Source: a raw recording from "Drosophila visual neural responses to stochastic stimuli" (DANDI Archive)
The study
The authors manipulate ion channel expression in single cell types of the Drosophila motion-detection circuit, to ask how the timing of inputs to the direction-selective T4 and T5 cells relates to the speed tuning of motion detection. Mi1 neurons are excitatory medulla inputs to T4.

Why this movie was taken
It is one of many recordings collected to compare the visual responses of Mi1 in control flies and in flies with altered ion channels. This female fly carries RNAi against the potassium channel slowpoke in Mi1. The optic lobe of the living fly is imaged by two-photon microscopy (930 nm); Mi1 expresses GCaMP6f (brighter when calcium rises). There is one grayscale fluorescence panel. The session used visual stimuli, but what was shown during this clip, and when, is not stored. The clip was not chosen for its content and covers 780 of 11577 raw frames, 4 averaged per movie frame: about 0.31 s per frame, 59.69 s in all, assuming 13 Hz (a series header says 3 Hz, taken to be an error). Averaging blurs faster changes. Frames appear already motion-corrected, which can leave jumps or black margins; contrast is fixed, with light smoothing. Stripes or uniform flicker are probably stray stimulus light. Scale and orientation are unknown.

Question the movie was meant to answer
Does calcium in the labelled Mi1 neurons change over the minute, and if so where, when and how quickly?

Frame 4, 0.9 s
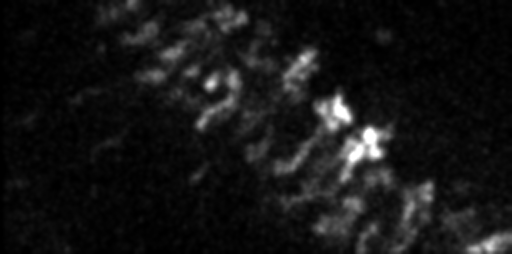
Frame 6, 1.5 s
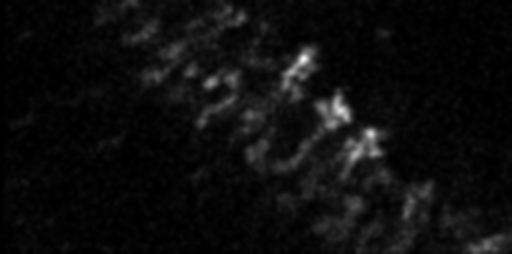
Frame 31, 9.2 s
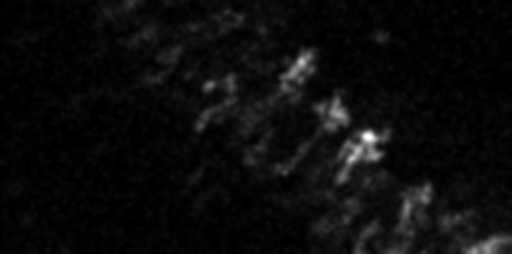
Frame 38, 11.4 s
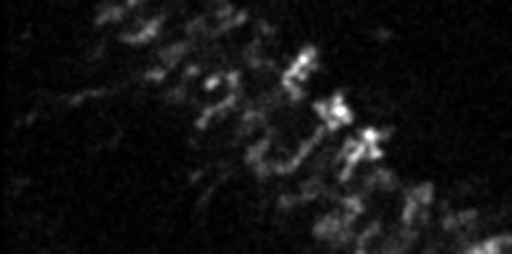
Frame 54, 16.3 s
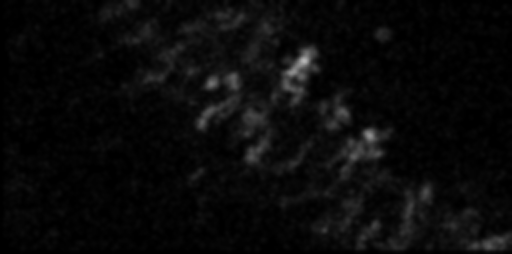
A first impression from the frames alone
The Mi1 pattern may recur about every 10 s. The notes describe irregular fluctuation, but their event times line up at roughly 10 s spacing. The middle cell is near its low at about 6.2-6.5, 16.3, 26.5, 37.2, 47.1-47.7 and 56.9 s. It is bright, usually with the lowest cell and upper-end columns, at about 0.9, 11.4, 21.5, 32.0, 42.2 and 52.3 s. A later phase of high activity in the lowest or middle cell falls near 4.3, 14.5, 25, 34.8, 45.5 and 55.4-56.0 s. If real, the simplest cause is a repeated stimulus sequence of about 10 s. Part of the stimulus timing could then be recovered and repeats averaged, although the background says it is lost. A slow intrinsic rhythm or chance alignment of many events is also possible. Signal that is largely forgotten after 0.6 s does not exclude an echo at 10 s. The period assumes 13 Hz.

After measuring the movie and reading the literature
Mi1 calcium follows a ten-second on-off cycle
In four of six fly recordings, including one control, many Mi1 visual neurons brighten for roughly 5 s and dim for roughly 5 s in every 10 s; a hidden visual stimulus schedule is the likely but untested cause, and the fast flickering inside the bright windows does not measurably repeat.

Mi1 neurons carry local light-increment signals to the T4 motion detectors. The first reader suspected that Mi1 activity in this minute recurs about every 10 s. What cannot be tested comes first: no stimulus record, no-stimulus movie or full raw recording was available, so the cause is inference.

The recurrence itself is seen. In the middle tuft, its neurite and the upper-end columns, autocorrelation peaks at 10.15 s (0.54-0.66), again near 20 and 30 s, and is strongly negative between (p=0.0005 each). It is not the whole row: the lowest tuft is marginal and a left column has none. Block by block, 184 of 238 exceed their own 99% noise level, and 172 of 238 are brighter in the predicted window in all six held-out cycles. It is a modest part of the activity, about 19% of block variance.

It is an envelope rather than a measurable replay. The middle tuft is 1.47-1.98 times brighter during about 5 s of each cycle. After removing the average cycle, fast detail does not carry over (-0.027); replay of 25% of the remaining variance would have given 0.068-0.142. None of four movies shows replay on average, although single lags in two reach 0.11-0.14. Averaging repeats for fast responses is therefore not supported.

The period is shared: 10.02-10.08 s in 4 of 6 movies, three slowpoke and one control, so slowpoke knockdown is not required. The other control has too little signal to judge, and the para fly shows brief, irregular sweeps of changing direction.

Could processing have made it? Stray light is unlikely. Registration shift carries some of the period, and removing it costs 29% of amplitude, but the middle tuft is unaffected. Aliasing by scanning or 4-frame averaging predicts one consistent phase slope down the image; slopes have both signs, though raw frames would settle it. A 60 s excerpt holds only six cycles, so persistence is unknown.

I favour a stimulus schedule of about 10 s (85%), perhaps alternating stronger and weaker noise (50%). Against the simplest full-field version, clusters in movie 259 peak at 2.1-3.0 s and 6.5-7.3 s. A spatially structured stimulus, adaptation or surround effects could explain that.

The source paper could not be opened. The nearest paper opened, PMC13211874, images Mi1 under stochastic bars without such a schedule in the passages read. What remains is mainly a way to recover lost stimulus timing; it is probably ordinary experimental design.

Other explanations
1. Exact 10 s sequence replayed (literal reading): under 5%. Residual correlation -0.027, -0.078, -0.065 and -0.047 in four movies, each below what 25% replay usually gives (5-95%: 0.068-0.142, -0.024-0.120, 0.046-0.156, 0.025-0.131). Against: single lags of 0.144 (452) and 0.107 (254) at three cycles, and tight high-pass 0.148 at lag 65 in 452. Replay below about 25%, or beyond 0.3 s resolution, is not excluded.
2. Intrinsic slow rhythm: about 7%. Would need periods within about 0.6% in four flies. No no-stimulus movie tests it.
3. Brain movement or registration as main cause: about 3%. See shift results; the middle tuft survives realignment. A movement that follows the stimulus could add to it.
4. Aliasing of fast flicker by scanning and 4-frame averaging: about 3%. A line-scan alias near 13 Hz predicts a phase slope of about 10 s per full height with one sign; measured 3.63, -1.35, -3.30, 0.98 s. Raw frames would settle it.
5. Stray light or scanner: under 2%; far-background amplitude 0.10 versus tissue 9.66 grey levels, though a nearer background did peak at 10.1 s, probably glow from tissue.
6. Sweeping bar or edge: about 8% (a stimulus cause, inside the 85%). The para movie has sweeps of both directions; the main movie has broad windows.
7. Chance: under 1%.

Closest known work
Nearest opened: PMC13211874 (passages). Same: Mi1 GCaMP6f under stochastic bars (12 bars, 20 Hz, 500 s). Differs: no 10 s on-off schedule in the passages read. Left as new relative to it: only a 10 s envelope in Mi1 calcium in this dataset, probably imposed by the stimulus.
PMC8371135 (opened, passages): OFF-pathway neurons, chiefly Tm9, ternary noise updated every 100 ms after 3 s of gray. Same stimulus family, other cells, no 10 s cycle in the passages read.
PMC9474608, source paper: not openable. Untested lead from memory: Clark-laboratory contrast-adaptation work with noise whose contrast switches every few seconds; not found by search.

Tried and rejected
Phase-randomised surrogates, the suggested test, cannot reject a rhythm: they keep the power spectrum, and their median peak (0.48-0.60) nearly equals the observed one. My first replay control (0.49-0.60) did not pass through the envelope-removal step and is replaced by a check. Mild high-pass filtering showed apparent recurrence (0.25-0.29 in 452) but lets envelope edges through. In-sample on windows are replaced by held-out cycles. Shared clock from raw frame 0: three movies fit (p 0.01), two always fit (p 0.92), four do not (p 0.10), so it is not claimed.

